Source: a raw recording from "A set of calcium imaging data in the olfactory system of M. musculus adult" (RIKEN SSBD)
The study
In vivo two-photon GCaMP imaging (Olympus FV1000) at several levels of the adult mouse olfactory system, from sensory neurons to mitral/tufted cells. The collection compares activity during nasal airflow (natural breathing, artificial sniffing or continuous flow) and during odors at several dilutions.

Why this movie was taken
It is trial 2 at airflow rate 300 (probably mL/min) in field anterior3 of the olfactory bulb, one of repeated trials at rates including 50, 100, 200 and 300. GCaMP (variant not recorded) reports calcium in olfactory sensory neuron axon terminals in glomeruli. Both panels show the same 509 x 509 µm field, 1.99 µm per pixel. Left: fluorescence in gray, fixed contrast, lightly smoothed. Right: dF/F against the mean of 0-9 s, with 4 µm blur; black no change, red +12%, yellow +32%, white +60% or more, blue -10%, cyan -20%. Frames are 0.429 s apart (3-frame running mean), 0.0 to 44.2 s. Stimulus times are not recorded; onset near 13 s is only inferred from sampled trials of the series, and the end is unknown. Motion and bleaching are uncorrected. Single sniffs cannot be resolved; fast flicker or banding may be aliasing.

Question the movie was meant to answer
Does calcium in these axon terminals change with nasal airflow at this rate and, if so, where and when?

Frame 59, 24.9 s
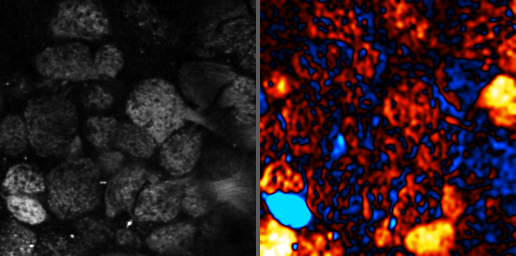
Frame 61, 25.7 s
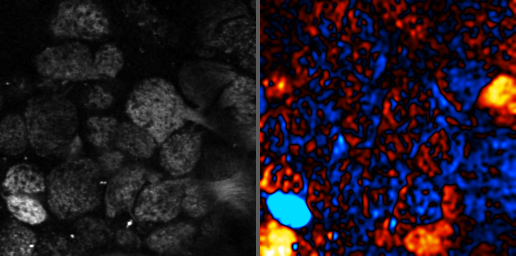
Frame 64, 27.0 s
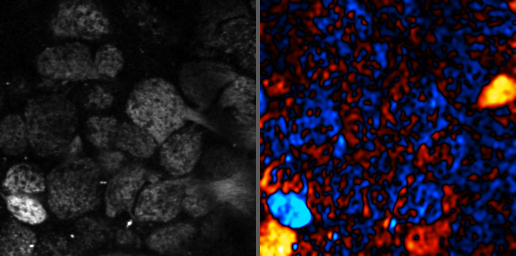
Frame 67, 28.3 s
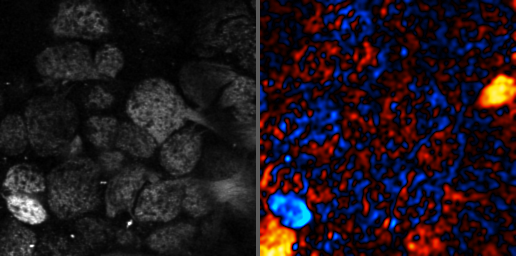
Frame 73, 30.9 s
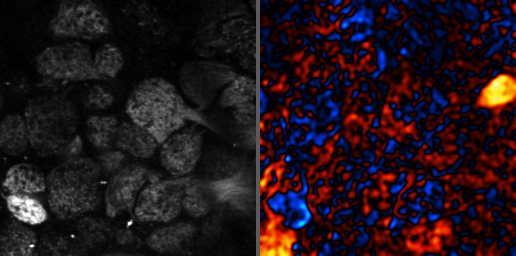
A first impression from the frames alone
Response that outlasts the shared collapse by about 20 s, with level stretches instead of a smooth decay. Seen: the lower lobe is near baseline by 27 s, but the upper lobe stays near 30% from about 25.7 to 33.5 s, steps to about 22-24%, is level again until about 40.3 s, and still holds about 17% at 44.2 s with a crisp border. My notes record the lobe split in every trial at this rate. Inference: extrusion or indicator unbinding should lower the signal continuously, so the level stretches suggest afterdischarge of these sensory neurons, perhaps a long-lived transduction current or retained ligand. A slight field-wide lift at about 30-35 s could help flatten the decay and make the step.

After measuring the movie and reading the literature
One glomerulus stays active long after airflow
When strong airflow through a mouse's nose appears to stop, most nerve-ending clusters in this view of the smell centre go quiet within seconds, but one keeps a raised calcium signal for about 20 seconds, in all five strong-flow trials examined.

What is missing comes first: no stimulus, breathing or spike record exists, so the cause cannot be tested, and the stepped form of the tail appears in only 2 of 5 strong-flow trials.

Each glomerulus gathers axons of sensory neurons sharing one receptor, so one that behaves differently points to something specific to that population. At the right edge two abutting lobes respond about equally to strong airflow (near 100% in linearised fluorescence). When the field collapses near 23.5 s, taken as flow end, the lower lobe is near baseline within a few seconds. The upper loses nearly half its signal quickly and then stays up, still 13 baseline SD above rest at the end.

The tail is present in 5 of 5 strong-flow trials: four at rate 300, with tail/plateau 0.53-0.55, and one at 200, with 0.64. Of 17 larger regions segmented without reference to the tail, only the one holding this pair keeps a clear late signal in all four rate-300 trials. Sub-pixel drift is shared by the lower lobe, and registration, field correction and a hand-placed box leave the tail in place. All this is one field of one animal.

The level stretches are less secure. In 5 of 5 trials one exponential misses a shoulder at about 29-34 s, so the decay is not simple. Three levels fit better than a smooth curve in this movie (p 0.02) and one other, but not in three; the drops come at different times, and slow random wander would look alike. A largest-drop test found nothing here (p 0.51) but had only 62% power.

What keeps calcium up? The quick first fall, and a quick fall after the brief rate-50 response, suggest that terminals can clear calcium fast, and a glomerulus with a larger response recovers promptly. I favour continued drive of the sensory neurons, most simply by retained chemical or slow transduction shut-off (about 60% together). A slow calcium pool filled by long activity (about 28%) fits the late decay and is not excluded. A late rise at rate 50 is one trial and shrinks with a different ROI, so I do not lean on it.

The probable source paper could not be opened. The nearest paper opened shows prolonged calcium in fly sensory axons after odour; mouse glomeruli responding to airflow are reported. A 20-s single-glomerulus tail after airflow in mouse was not found, but key papers were closed. Closing the nostril or silencing the epithelium just after flow ends would decide between drive and clearance.

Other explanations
1) Slow calcium clearance, buffering or mitochondrial release in these terminals (about 28%). For: slow late decay; long strong activity could fill a slow pool that a brief rate-50 response does not. Against: fast first fall in the same lobe; response size does not explain it, since bottom-centre peaks higher (1.62-1.79) but is at 0.09-0.18 by 26 s.
2) The mouse's own breathing or room odour after flow (about 9%). For: seconds-scale wobble of the tail. Against: flat pre-flow baseline, declining tail. Breathing not recorded.
3) Motion, focus, blood volume or field-wide lift (about 3%). For: x shift up to 0.75 px; field dip then lift of up to about 0.06. Against: adjacent lobe and quiet pixels lack the tail; it survives correction.
4) Discharge with discrete levels (the reader's reading), within the 60% above, low. For: three levels beat smooth in 2 of 5 trials, this movie included. Against: 3 of 5 do not, times differ, and slow random wander would also look like levels. Even real levels would not identify afterdischarge over varying ligand.

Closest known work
Nearest opened: PMC5960692 (passages read): Drosophila receptor-neuron axons, 10-s odours, glomeruli classed as on, off or prolonged, with calcium outlasting the odour. Same: prolonged, reproducible, glomerulus-specific tail in sensory axons. Differs: fly, odour, GCaMP1.3. Left as new: mouse, airflow, about 20 s, next to a lobe that stops.
PMC6768483 (passages read): mouse sensory-neuron glomeruli in the lateral bulb respond to clean-air flow and pressure change, dorsal ones hardly. Same: airflow-sensitive glomeruli. Differs: no 20-s tail in the passages read.
PMC7073388 (passages read): equal decay times in paired homologous mouse glomeruli; no long tail in the passages read.
PMC13066794 (passages read): persistent post-odour activity in mouse mitral/tufted cells; says sensory-neuron activity largely ceases after odour offset, which contrasts.
PMC7335155, PMC9352350, PMC5615249, PMC4585128, PMC3398873 (keyword passages only): nothing on such tails found.
PMC3761593 (afterimage), PMC2227320 and PMC4294259 (mechanosensitivity): not in the open collection, not read. PMC8270923 (Xenopus): abstract only, not opened.

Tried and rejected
Drift or focus as cause: rejected. Shot noise as source of the wobble: shot noise is 0.003-0.005 against a wobble of 0.023-0.031, so it is real light change, but near the baseline ROI fluctuation (0.018-0.023). My earlier statement that steps have no support beyond noise: withdrawn after; they are favoured in 2 of 5 trials. Steps locked to trial time: rejected. Trough then rebound at 26-31 s: in 300_1 and slightly 200_3, mostly removed by field correction in the other rate-300 trials; not claimed. Carry-over between trials: no consistent baseline decay (slopes -0.04 to +0.10 per 10 s). Slow decay elsewhere: bottom-left decays smoothly to 0.01-0.08 by 42 s at rate 300, and bottom-centre keeps about 0.03-0.12, so the tail is extreme rather than wholly unique. The 'nbr' ROI had only 13 pixels and is not evidence.

